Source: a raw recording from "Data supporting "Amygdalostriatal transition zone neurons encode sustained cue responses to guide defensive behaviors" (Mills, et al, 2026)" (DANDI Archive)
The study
The amygdalostriatal transition zone (ASt) lies between the amygdala and the tail of the striatum. The authors imaged its Drd1a- or Drd2-expressing neurons in freely moving mice, in a task with a reward tone and a shock tone or in contextual fear conditioning, to ask how they represent threat and reward cues and how this relates to defensive behaviour. In control mice, tones and outcomes were unpaired.

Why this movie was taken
It is one of many recordings, imaged trial 10 of 31 from male Drd1a-Cre control mouse 6891, with the control counterpart of the shock tone. A head-mounted one-photon Miniscope images a calcium indicator (not named) in Drd1a neurons; it brightens when a neuron is active. Left: fluorescence, mostly out-of-focus glow. Right: local change from each pixel's baseline (30th percentile of the clip), smoothed over space and 3 frames, diffuse background subtracted; active cells are bright spots, paired light and dark edges residual motion. The clip lasts 21.09 s (159 frames, about 0.13 s each, 2 raw frames averaged), motion-corrected by the authors. Tone starts at 8.9 s, nominally for 10 s; mouse in reward port 0.0-0.9 and 8.9-9.5 s. Shock or reward deliveries are not logged. Scale not recorded.

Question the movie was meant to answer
Does activity of Drd1a ASt neurons change around a tone that predicts neither reward nor shock, and if so in which cells, when and for how long?

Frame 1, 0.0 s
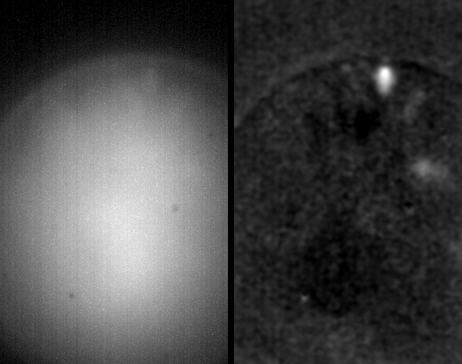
The Drd1a neurons of the ASt are, as in neighbouring striatum, probably mostly GABAergic spiny projection cells. Such cells sit at a hyperpolarised rest and fire when convergent glutamatergic input, from cortex and thalamus for example, pushes them to threshold; dopamine acting on D1 receptors makes them more excitable. Spikes open voltage-gated calcium channels, and the indicator reports the calcium that enters. Because calcium is cleared and the indicator unbinds more slowly than a spike lasts, a brief burst can outlive itself as fluorescence. The experiment asks whether these cells respond to a tone that this control mouse has had no consistent reason to link to shock or reward.

The tone is still 8.9 s away and the mouse is in the reward port, yet the population is already sparsely active. One neuron near the lens edge is well above its own baseline, and a fainter, broader source lies deeper in the field, perhaps an out-of-focus cell or several overlapping ones. Most of the remaining tissue shows no distinct active cell. The bright neuron may be firing with port occupancy, reward consumption or movement, or spontaneously; one frame cannot separate these. The dark patch beside it could be signal below baseline or a product of background subtraction, so I would not call it inhibition.

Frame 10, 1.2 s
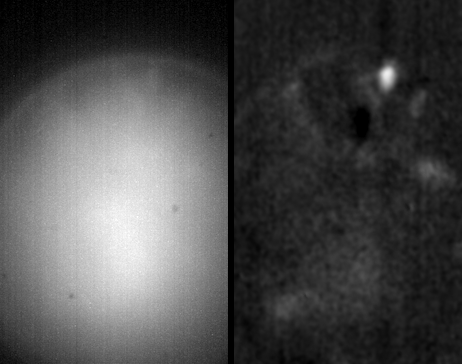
The brightest neuron stays active as the mouse leaves the port at about 0.9 s, its calcium signal showing no clear step before or after. This weakens the idea that it fires only with port occupancy, though slow calcium decay could carry the signal past the exit. Sustained or repeated spiking is the likelier source of a signal that barely falls in over a second. The fainter source deeper in the field also persists.

Around the exit, a dim, diffuse source appears on the opposite side of the field, and by 1.2 s a broad central area has gone from darker to slightly lighter than its surroundings. This may be summed activity of out-of-focus cells and neuropil as the animal starts to move, but the lens-rim outline fades at the same time, so shifting tissue or background light could also explain it.

The dark patch has tightened to a compact, roughly cell-sized shape, so it may be a neuron quieter now than in most of the clip, not necessarily an inhibited one.

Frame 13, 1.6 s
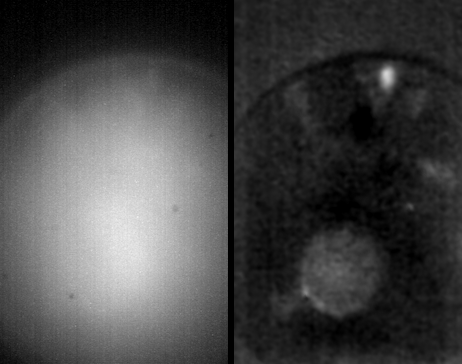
The main event is a wide, round source that switches on about 0.2 s after the mouse leaves the port. It climbs from 1.1 s to a peak near 1.9 s, about 2% above the ring of tissue around it, with no such change in the preceding second. It starts while the overall glow is still rising and keeps climbing as the glow falls, and that area is brighter at other moments when no disc is seen, so neither general dimming nor saturation explains it. A fast local rise is what calcium entry during a burst would give. The disc is four to five times wider than the in-focus neuron, so the best guess is one Drd1a neuron, or a small group, far from the focal plane and blurred into a disc. In other one-photon recordings, out-of-focus fluorescence is a large part of the fluctuating background (PMC5871355). Something changing in the light path is not excluded. This makes the central lightening at 1.2 s probably the start of local activity.

The brightest neuron stays active but dims somewhat, as do the fainter sources. The whole-tissue glow falls over the same 0.4 s and the lens rim darkens, so a focus or tissue shift may account for part of those losses. Two tiny spots, including one on the disc's rim, coincide with fixed specks and are not neurons.

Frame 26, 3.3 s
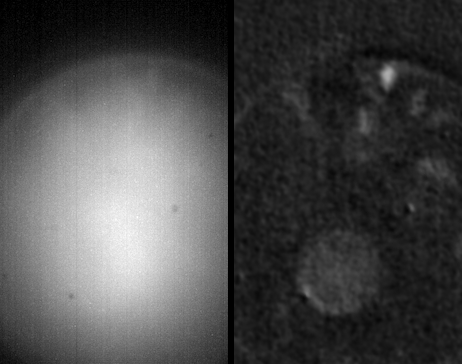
A second Drd1a neuron has probably become active. The compact dark patch near the brightest cell fills in by about 2.4 s, and a narrow bright spot stands in its place by 2.8 s, still there but slightly fainter at 3.3 s. A rise within about 0.5 s followed by slower fading suits a short burst of spikes, with calcium and indicator outlasting it. This supports the earlier guess that the patch was a cell quieter than its own baseline, whether through weaker excitatory drive or inhibition. A brief oblique line beside it suggests some tissue shift, which may contribute.

The brightest neuron fades gradually but remains active, probably firing less as calcium is cleared, while the fainter sources persist. The wide round source decays smoothly, losing about half its contrast in roughly a second, and it does so while the overall glow rises, falls and rises again. A fast rise and slower decay that ignore the glow look like a calcium transient in an out-of-focus cell or group rather than a lighting effect.

With the tone over 5 s away, these changes must be spontaneous or tied to behaviour after port exit, so later responses must be judged against this shifting background.

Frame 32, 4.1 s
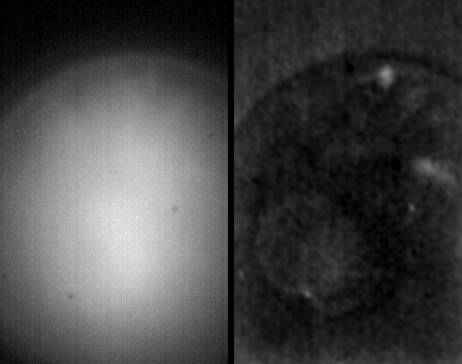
Activity within the Drd1a population appears to be passing from one site to another. The source deeper in the field, faint since the start, strengthens from about 3.3 s and stays high through 4.1 s, even as the glow from the whole tissue falls. A local rise against general dimming suits new spiking and calcium entry there, in one out-of-focus neuron or several overlapping ones, since the signal is broad and elongated.

The narrow neuron that lit up at 2.8 s fades almost to background, as expected once a short burst ends, and the long-active neuron near the lens edge weakens further. These losses are less certain: the lens rim darkens and the bright neuron's outline changes, so a tissue or focus shift probably contributes.

A second wide disc rises from about 3.5 s beside the first and overlapping it, then both fade by 4.1 s. It is about the same size but has its own centre and its own time course, so it is better explained by another deeply out-of-focus source than by the first one shifting; how many cells each disc contains cannot be told. The tone is still almost 5 s away, so none of this is a response to it.

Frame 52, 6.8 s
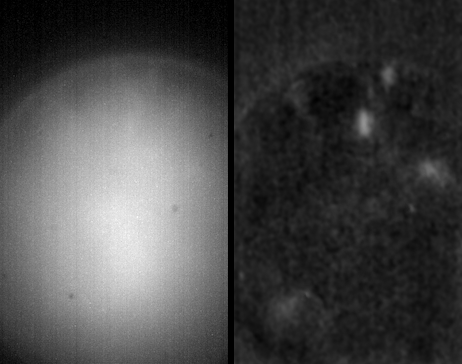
The Drd1a neuron that fired at 2.8 s fires again, more strongly, just before 6.8 s. The new signal sits on the same site, so this is probably one cell bursting repeatedly, with a quiet gap of about 2.5 s between. The site is near background through 6.4 s, then a compact, cell-sized signal appears within about 0.4 s, as expected when clustered spikes admit calcium faster than it can be cleared. Tissue shift is a poor explanation, since the spot has no matching dark edge and its neighbours stay in place.

The deeper source declines from 4.1 to about 6.2 s, then brightens again at nearly the same moment. It returns rounder, with its peak slightly displaced, which could mean several overlapping neurons rather than one. Shared excitatory input might drive both sites, but one coincidence cannot show this. A broad glow on the opposite side also grows from about 6.0 s. It is at the site that brightened around port exit, so a second episode there fits an out-of-focus cell or group that is intermittently active.

The lens-edge neuron keeps fading slowly, probably as its firing wanes. The tone is still 2 s away, so these bursts are spontaneous or linked to unlogged behaviour.

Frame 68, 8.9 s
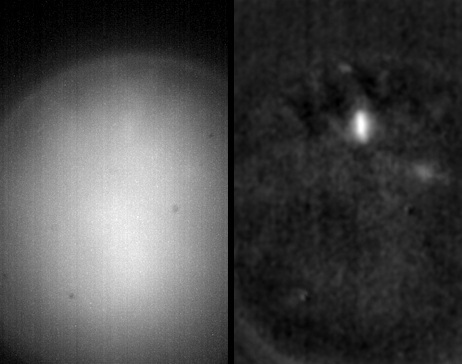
The neuron that burst at 2.8 and 6.8 s fires again, and hardest, before the tone. Its calcium signal sinks until about 7.6 s, then climbs steeply to a peak near 8.5 s and is still high at 8.9 s. A larger rise on a decaying earlier one suggests a longer or faster spike train, probably from a new volley of excitatory input. The rise begins about 1 s before tone onset, too early for the three-frame smoothing to explain. The mouse's body is almost still during most of this climb, so locomotion is an unlikely driver. Because the mouse enters the port at 8.9 s, the burst could accompany preparation or reward expectation, but one trial cannot separate that from spontaneous firing.

The deeper source dips and then strengthens again by 8.5 s, a second near-coincidence with this neuron, which makes shared input somewhat more plausible. A sharply bounded round source lights up at the far side from 7.1 s, peaks near 7.5 s and decays over about a second, and a fainter one follows near 8.0 s. They rise while the overall glow is low, so further out-of-focus neurons firing briefly are the likelier cause. The older opposite-side source fades out by 8.9 s.

The lens-edge neuron loses its signal by 8.9 s, probably as firing ends, though movement around the rim may help hide it. Any tone response must be separated from lingering calcium.

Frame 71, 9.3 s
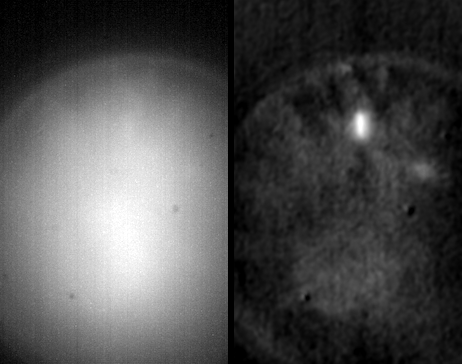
In the first 0.4 s of the tone no in-focus Drd1a neuron becomes newly active, but a wide, out-of-focus source brightens. It largely overlaps the round source seen after port exit at 1.1 s, is about the same size, and rises from about 8.9 s to a peak near 9.1 s at roughly a third of its earlier strength. If it is a defocused neuron or small group, it has fired at the moment of tone onset and of port entry. The two coincide here, and the earlier rise came with no tone, so a response to the sound alone cannot be claimed.

The neuron that burst before onset stays bright and roughly level, without a distinct second burst, so the tone adds nothing obvious to its pre-tone activity. The deeper source also holds roughly steady.

The glow of the whole tissue then jumps, most steeply after 9.2 s, so the local rise comes first. Many out-of-focus neurons and neuropil processes could brighten together, but the lens rim brightens too and the fixed specks deepen, as expected if more light reaches the sensor everywhere. A focus or tissue shift as the mouse moves in the port is at least as likely. A blood-volume response would probably be slower. A short-latency response of one diffuse source is therefore possible, and a population-wide one unproven.

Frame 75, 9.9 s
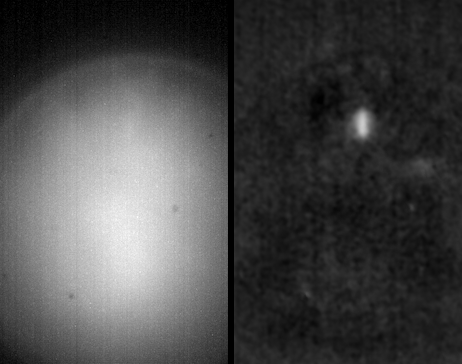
One second into the tone, no new Drd1a burst has followed the brief rise at onset. The neuron that fired before onset fades smoothly after about 9.5 s, as expected when spiking has eased and calcium is being pumped out. The deeper source fades too, mostly after 9.6 s, though some of that loss may be shared with the general dimming. The wide source that brightened at onset has already lost more than half its contrast, so whatever drove it was short.

The tissue-wide glow holds until about 9.5 s and is almost gone by 9.9 s, so it lasts under a second. The lens rim fades with it and the fixed specks lose their dark contrast, one turning slightly light. The fall begins as the mouse leaves the port, while the tone continues. This strengthens the focus or tissue-shift reading of the general glow, although a brief neuropil response, with calcium clearing quickly from thin processes, is not excluded. A dark patch toward the lens edge now stands out more, but uneven dimming could produce it, so it is not evidence of inhibition.

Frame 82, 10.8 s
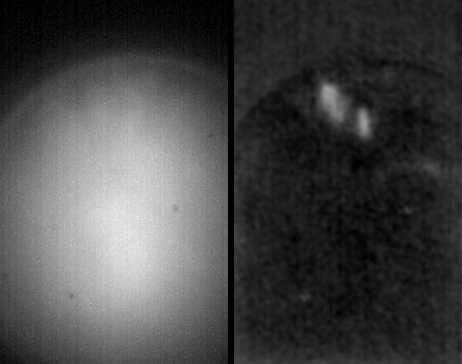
A new Drd1a source near the lens edge switches on during the tone. It is absent at 10.4 s, faint at 10.5 s and strong by 10.8 s, so calcium is entering faster than it can be cleared, probably during a spike train. It brightens while the glow and lens rim darken, which argues against a general optical cause. Its broad, oblique, uneven shape suggests either two neighbouring neurons or one blurred by depth. It lies well away from the lens-edge neuron active at the start, on the other side of the neuron that burst before the tone, so it is a different cell or pair. It overlaps the dark patch seen at 9.9 s, which may therefore have been a quiet cell.

The onset comes about 1.6 s after the tone began and 1 s after port exit, as the mouse starts to move faster. That is late for a direct auditory volley, so movement, arousal or spontaneous drive is at least as plausible. In the nearby ventral tail of the striatum, some D1 neurons fire when mice start to move after freezing (PMC9897731), though whether this mouse had frozen is not recorded.

The neuron that burst before the tone keeps fading and narrowing without a new rise, and the deeper source is now barely visible.

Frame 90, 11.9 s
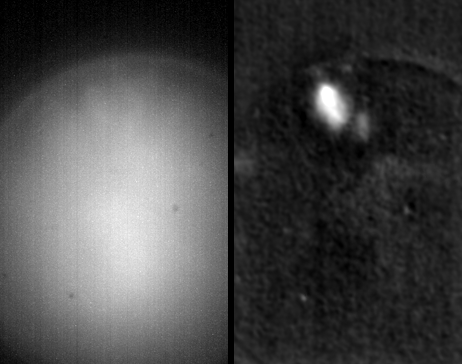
The Drd1a source near the lens edge keeps firing and becomes the strongest signal so far. Its calcium climbs steeply until about 11.3 s and then stays high through 11.9 s, 3 s into the tone. A rise of roughly 0.8 s followed by a plateau points to a sustained or repeated spike train, with calcium entry roughly balancing clearance, although the brightest part is clipped and could hide further change. Its uneven lobes merge into one elongated oval, brightest toward the rim, so one blurred neuron and two active together both remain possible.

The neighbouring neuron that burst before the tone keeps fading. Spiny projection cells can inhibit each other through axon collaterals, but its decline began before this source switched on, so ended firing and calcium clearance suffice.

The faint central lightening by 11.9 s comes as the rim changes, so tissue shift may explain it. Sustained activity during the tone is clear, but a link to the sound is not.

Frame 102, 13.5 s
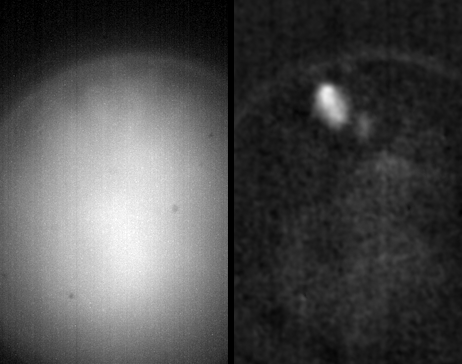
The Drd1a source near the lens edge passes its peak and begins to wind down while the tone continues. Its signal falls gradually from about 12.1 s but is still strong at 13.5 s, so firing has probably slowed as pumps clear calcium, with residual spiking or slow indicator unbinding stretching the decay. The tissue glow dips until 13.2 s and then recovers, yet the source does not rebound with it, which supports a real loss of calcium. With more than 5 s of tone nominally left, this activity does not simply track the sound's duration.

As clipping ends, a brighter lobe toward the rim and a dimmer one deeper reappear. They fade together, which fits two co-active neurons or one unevenly blurred cell. The neighbour that burst before the tone is almost gone. The dark surround at 12.7–13.2 s vanishes as the rim brightens again, so it is not evidence of lateral inhibition; the renewed central lightening is equally suspect.

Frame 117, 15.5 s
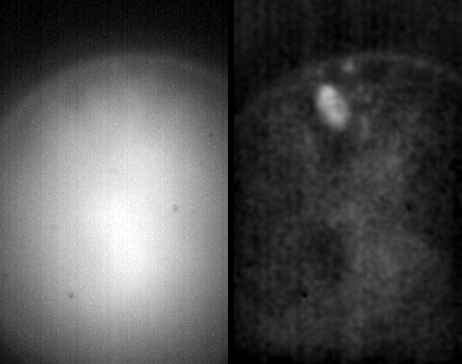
The Drd1a source near the lens edge keeps winding down while the tone nominally continues. Its signal falls slowly and without a new rise, yet is still well above baseline at 15.5 s, more than 3 s after the decline began. Such a long tail probably reflects continued low-rate spiking on top of slow calcium clearance and indicator unbinding. The whole-tissue glow grows by 15.5 s while this source dims, so the loss is unlikely to be optical. The lobe toward the rim and the deeper one lose nearly the same fraction of their signal, each keeping a little under 60% of its level at the plateau. That parallel decay fits one unevenly blurred neuron at least as well as two cells, which would have to be firing in step.

The neighbour that burst before the tone has almost returned to background. A small spot at the rim comes and goes with the glow, as it did near 9 s, so I would not call it a neuron. The broad central lightening strengthens as the fixed specks darken, again suggesting more light or a focus shift, though out-of-focus neuropil could contribute.

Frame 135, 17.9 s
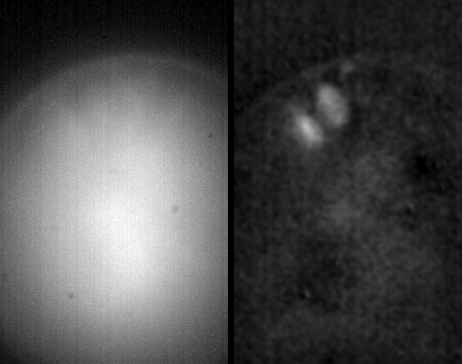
A further Drd1a source, beside the long-active lens-edge source, begins a strong burst late in the tone. It is not distinct at 17.1 s, clear at 17.5 s and at its brightest near 17.8 s, so calcium is entering much faster than it is cleared, as during a dense spike train. It rises as the tissue glow and rim dim, without a matching dark edge and with its neighbour in place, which makes tissue shift unlikely. Its narrow bright core in a softer halo suggests one neuron with out-of-focus signal or processes around it.

This onset, more than 8 s into the tone and well over 1 s before its nominal end, fits neither a prompt onset response nor an offset response. Movement, other behaviour or spontaneous drive is at least as likely.

The older source keeps fading without a new rise, so the two are not firing in step. A dark patch emerges from about 16.3 s at the site of the deeper source that was active before and early in the tone. Its signal has been falling since about 9.5 s and is now below its own baseline, so this group has probably gone quiet. Less drive is enough to explain that; active inhibition cannot be shown.

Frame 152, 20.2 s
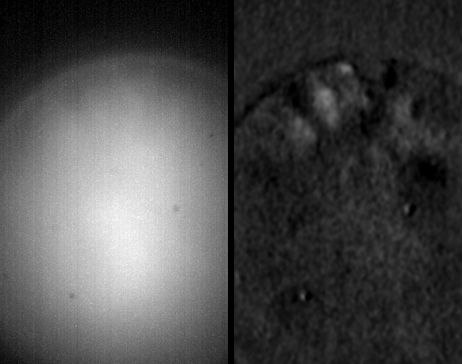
The late-firing Drd1a neuron ends its burst and its calcium clears, starting before the tone's nominal end at 18.9 s. Its signal is highest near 17.8 s, is already falling by 18.0 s, drops below its older neighbour's by about 19.2 s and is weak at 20.2 s. Firing therefore began and eased within the tone, so tone offset did not stop it.

The wide, out-of-focus source that rose at 1.1 and 8.9 s brightens again, from about 18.6 s to a peak near 18.8 s, and fades within about half a second. It has the same place and size as after the first port exit. If it is neuronal, this brief burst begins about 0.3 s before the nominal end of the tone, while the mouse is moving fast, so it is not an offset response. No distinct new burst follows offset.

The older source fades much more slowly, with a half-time near 5 s against one to two seconds for its neighbour. If both cells handle calcium alike, indicator kinetics alone cannot explain its long tail, which supports the earlier guess of continued low-rate spiking.

By 20.2 s, the glow drops, the lens rim darkens and the fixed specks gain paired light and dark edges, so tissue or focus shift probably exaggerates the final losses and could create the patchy signals near the rim. The dark patch at the deeper source's site persists through these changes, as expected of a group that stays quiet.

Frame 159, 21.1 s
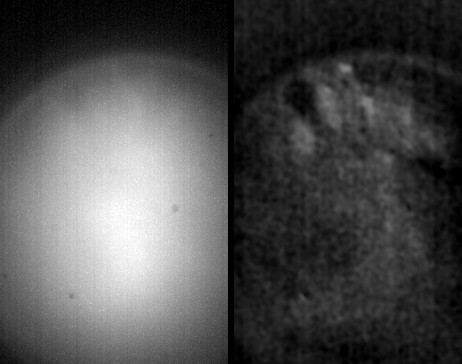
No Drd1a neuron begins a convincing new burst in the last second, about 2 s after the tone's nominal end. The older lens-edge source has stopped falling and is still above baseline at 21.1 s, roughly 10 s after it switched on, consistent with residual low-rate spiking above slow calcium clearance; a slight rise at the very end comes with the returning glow. A narrow spot deeper than the rim and a broad band beside it brighten by 21.1 s, after a small spot at the rim flares near 20.7 s. Weak neuronal activity is possible, but the glow and rim brighten too, and the fixed specks lose their paired edges, so tissue settling back probably explains much of this. A dark patch at the site of the first lens-edge neuron fills in while another beside the older source grows, so neither is good evidence of changed inhibition.

Across this trial, a few Drd1a neurons fire at staggered times before and during the tone, lasting from a second or two to many seconds. No in-focus cell responds promptly at onset or offset. One wide, out-of-focus source did brighten at onset, but port entry came at the same moment and the same source brightened at other times too. This fits ongoing or behaviour-linked drive better than a uniform tone response, but only comparison across trials could exclude a weak or variable one.

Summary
The Drd1a neurons of the ASt are probably inhibitory spiny projection cells that stay quiet until excitatory input drives them to spike. Calcium then enters, and the indicator reports it with a lag. In this trial a few cells or small groups were active, at staggered times. A neuron near the lens edge was active from 0 s and faded by 8.9 s. A deeper source, possibly several cells, rose near 4, 7 and 8.5 s, then declined and fell below its own baseline after 16 s. Another neuron burst three times, at about 2.5, 6.6 and, hardest, 8 s, then faded through the tone. Beside it, a source switched on at about 10.5 s, stayed high through 12 s and decayed over roughly 10 s. A further neuron burst at about 17.4 s and was falling by 18.0 s. Wide round sources, probably neurons far out of focus, rose and decayed at several places; one did so at 1.1, 8.9 and 18.6 s. Tissue or focus shifts probably caused most changes in overall glow.

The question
Partly. During the tone two in-focus sites changed: the source that rose about 1.6 s after onset and remained detectable to the end (10.5–21.1 s), and its neighbour, active for about 2–3 s from 17.4 s. The neuron bright at 9.9 s had begun firing before the tone. No in-focus cell responded promptly at onset (9.3, 9.9 s) or offset (20.2, 21.1 s). One wide source brightened for under a second at onset, but the mouse entered the port at that moment and the source also rose after port exit and shortly before offset. These timings suggest spontaneous or behaviour-linked firing more than a uniform tone response. Other work is mixed: photometry in naive mice found no tone response in direct-pathway cells of the striatal tail (PMC12139847), whereas single-cell imaging found small tone-responsive subsets in its ventral part (PMC9897731). One trial without full behavioural records cannot show that the tone caused, or did not cause, this activity.

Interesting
First, one neuron's strongest burst began about 1 s before port entry and tone, while the body was almost still. It could reflect preparation or reward expectation. Confidence is high in the timing, low in the meaning. Aligning its activity to all port entries, with and without tones, would test this.

Second, the wide source brightened near port exit, at port entry with the tone, and again late in the tone. It could be a defocused cell or group marking behavioural transitions, or a light-path effect. Confidence is moderate that it is neuronal, low that it is event-linked. Refocusing the lens and aligning many trials would test both.

Third, nearby sources decayed differently: one with a half-time near 5 s, its late-firing neighbour in one to two. Sustained drive to one is plausible, but overlapping cells, calcium buffering or indicator level could differ. Confidence is moderate. Single-cell two-photon imaging with electrical recording would separate spiking from calcium kinetics.

Fourth, neighbouring sites near the lens edge peaked in turn, near 8.5, 11.5 and 17.8 s. This could be a local sequence shaped by shared input or mutual inhibition, or chance among the few cells in focus. Confidence is low. Cross-trial order against shuffled data would test repeatability; silencing one cell while recording its neighbours would test inhibition.

